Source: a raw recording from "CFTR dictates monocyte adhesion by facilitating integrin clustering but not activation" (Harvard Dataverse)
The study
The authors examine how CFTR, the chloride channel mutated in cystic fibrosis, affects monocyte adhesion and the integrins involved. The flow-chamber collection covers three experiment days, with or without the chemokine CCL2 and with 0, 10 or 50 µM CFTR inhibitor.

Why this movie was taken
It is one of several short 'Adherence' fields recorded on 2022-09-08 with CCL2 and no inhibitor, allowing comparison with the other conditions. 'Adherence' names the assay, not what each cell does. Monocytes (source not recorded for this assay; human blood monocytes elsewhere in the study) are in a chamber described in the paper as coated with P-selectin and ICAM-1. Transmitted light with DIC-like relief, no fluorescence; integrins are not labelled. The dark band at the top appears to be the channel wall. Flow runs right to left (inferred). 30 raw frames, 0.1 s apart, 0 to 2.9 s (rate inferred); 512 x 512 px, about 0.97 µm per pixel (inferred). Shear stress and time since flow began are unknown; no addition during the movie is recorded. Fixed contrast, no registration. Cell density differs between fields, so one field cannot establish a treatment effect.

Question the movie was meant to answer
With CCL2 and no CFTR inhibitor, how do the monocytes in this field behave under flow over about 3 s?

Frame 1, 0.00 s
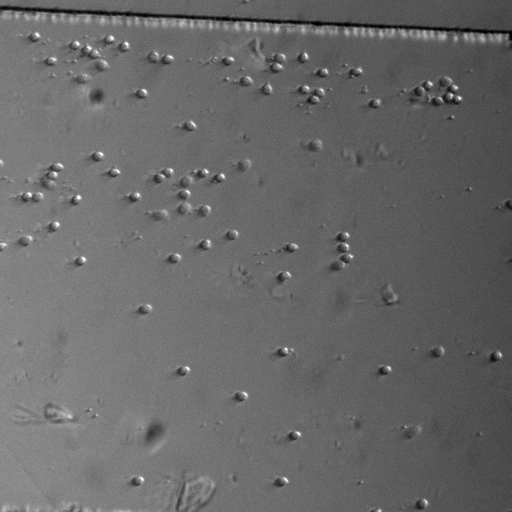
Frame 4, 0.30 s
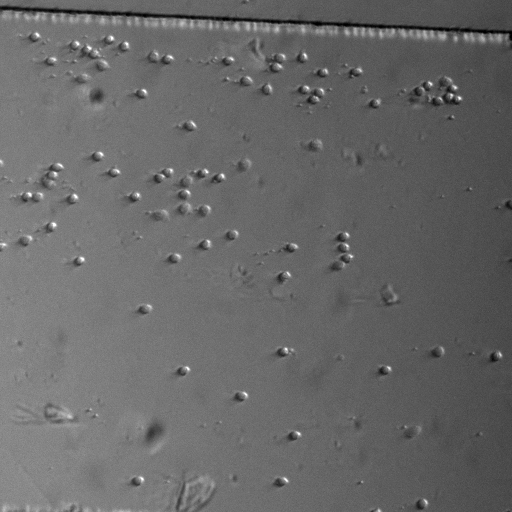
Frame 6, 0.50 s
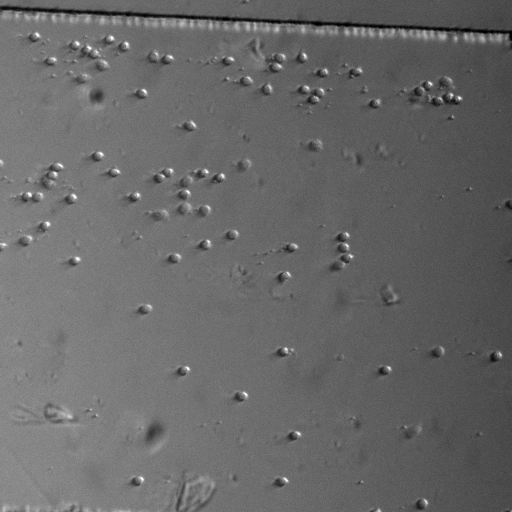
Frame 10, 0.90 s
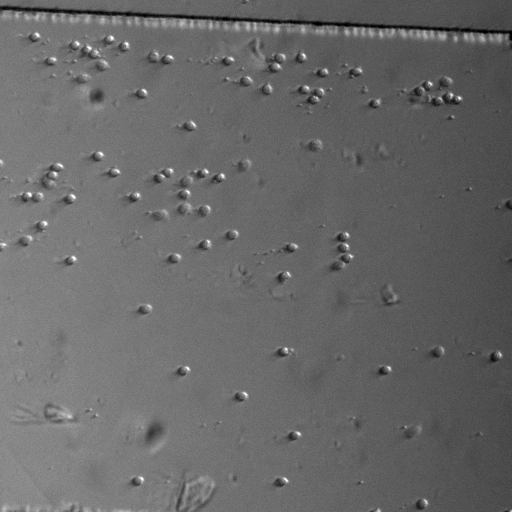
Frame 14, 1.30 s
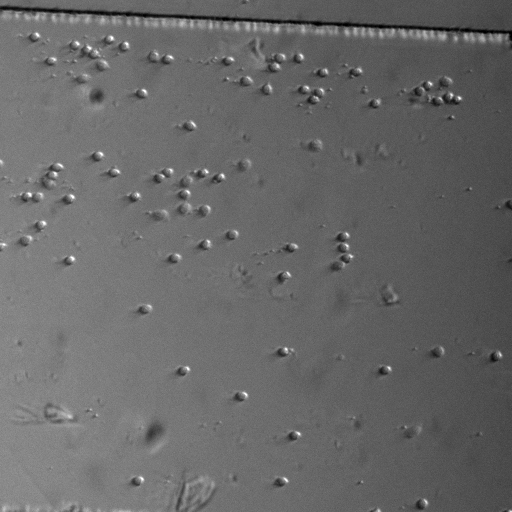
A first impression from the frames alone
The detached monocyte acts as a built-in shear probe and suggests strong flow at the floor. Seen: a cell that had been almost motionless leaves between 0.4 and 0.5 s. Its trail is about 170 µm long in one frame, and it later travels at 2.5 mm/s or more (earlier measurement). It starts at the floor, so its early speed reports flow in the layer that loads the attached cells better than trails of unknown height do. Established: a sphere close to a wall in shear moves at roughly 0.5 to 1 times shear rate times radius. Inference: with a radius of about 6 µm, 2.5 mm/s gives roughly 400 to 800 per second, or about 3 to 8 dyn/cm2 in dilute medium. If so, rollers averaging 3 to 10 µm/s are braked several hundred-fold, and the holding cells resist a substantial load. The frame rate and pixel size are inferred and the cell may have lifted off the floor, so the shear value is provisional. The ratio of free to rolling speed does not depend on either calibration.

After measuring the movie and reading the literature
Torn-off monocyte crosses neighbours, so floor-flow estimate fails
A stuck monocyte tears loose and reaches about 2.5 to 3 mm/s within about a tenth of a second, but its straight path runs across cells still stuck downstream, so it was probably above them and its speed likely overstates the flow at the chamber floor.

Height was never measured in this movie, and that is what a shear estimate from a freed cell needs. What follows is an inference from paths.

A monocyte in a cluster near the side wall does tear loose. It is intact in frame 5, a 20% ghost in frame 6 and gone in frame 7. Its trail begins at the vacated site with nothing upstream, covers about 175 px in frame 6 and at least 262 px in frame 7. That is about 2.5-3.1 mm/s with the inferred calibration; trail brightness alone allows about 204-390 px per frame depending on blur.

Four rollers averaged 3.0-9.7 um/s, while 68 of 76 tracked cells did not move. The freed cell was about 260 to 1,000 times faster, a ratio free of both calibrations. It shows that bonds brake rollers strongly, which is established.

The shear value is weaker, because it assumes travel along the floor. The trail is straight to about 1 px and, at 4 of 4 adhered cells tested, its signal lies on the cell itself, with no sideways detour, while those cells stayed still. In CCL2 field 5 a second freed object at about 2.4 mm/s crosses 2 of 2 cleanly testable cells; a third was contaminated and dropped. So 2 of 2 measurable trails and 6 of 6 clean crossings speak against floor contact. Two round cells cannot share one floor position, so the freed cell was probably above its neighbours there. That implies about 1.1-2.4 dyn/cm2 in a deep channel and up to 4.6 in a 29 um one, not a firm 3-8.

Some results do not help this reading. Trail blur gives no sign of rising. Speed is not clearly different over cells than between them. One crossing is weak on the fitted line (z 2.6) and better 2 px aside. Adhered cells may be flat.

Could the imaging produce it? The trail exists because a long exposure averages a moving cell, and each image is a projection through depth. Projection is why overlap is compatible with different heights, and why the height is inferred. Background subtraction could fake signal on a neighbour that moved, but these shifted by 0.02 px or less, and 18-21 trail-free frames per movie set the null.

The source paper could not be opened and the record gives no shear. Streak-length shear calibration with beads is published in PMC4928115. What remains new is small: the paths, and the caution that follows. Cause of detachment, lifting mechanism and re-capture are untested.

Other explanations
1) Floor contact throughout, shear 3-8 dyn/cm2 (3-13 for radius 4.5-6 um and 2.5-3.0 mm/s). For: steady speed, little blur; an earlier neutrophil study with comparable coating used 6 dyn/cm2 (PMC5013657). Against: 6 of 6 clean crossings. Floor contact throughout about 0.15; true shear in 3-8 by any route about 0.45.
2) A free cell passing overhead by coincidence. Against: no upstream trail in frames 4-7, trail starts at the vacated site. About 0.03.
3) An incoming cell knocked it off. Same evidence against. About 0.03.
4) Side-wall slowing: the path is about 62 px (60 um) from the side wall, so local shear may be below mid-channel. Not separable without chamber height; segments very near walls advance about 110-165 px/frame, another crosses at 392 px/frame or more.
5) Calibration: frame interval and pixel size are inferred and absolute shear scales with both.

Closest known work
Nearest: PMC4928115 (opened). It calibrates wall shear from bead streak length divided by exposure time. Same streak principle; beads near the channel axis with known geometry there, a detached cell of unknown height here. It also reports neutrophils rolling at 5.2 um/s at 6-10 dyn/cm2, near the rollers here.
PMC5663538 (opened): separates rolling from free flow at 125, 250 and 375 um/s at 0.5, 1.0 and 1.5 dyn/cm2; other cells and chamber, no detached cell as probe.
PMC5013657 (opened): neutrophils on P-selectin/ICAM-1/IL-8 at 6 dyn/cm2 in 29 um channels; not stated to apply here.
PMC3281875 (opened): near-wall velocimetry, local shear altered around adherent cells.
PMC8230032: abstract only.
Left as new: two cell trails that cross adhered cells, and the warning that this voids a floor-contact shear estimate. One search for such paths found nothing relevant, which is weak evidence of absence.

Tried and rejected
Sub-frame reconstruction of the start summed to only about 0.5 of the exposure, so no acceleration curve is claimed. Trail width as a height gauge was inconclusive. One tracker jumped between cells, and the 6 px 'move' at the departure site in a check is such a jump. The cell-loss detector gave many false positives from displaced cells; only cases checked by eye were used. Low-blur fits for frame 7 in a check converged to a wrong line and were ignored. Crossing-cell speeds were only read from segment ends. The contaminated third crossing in CCL2 field 5 was dropped. The first draft's argument from the smaller object's speed is withdrawn, because its size was judged by eye.

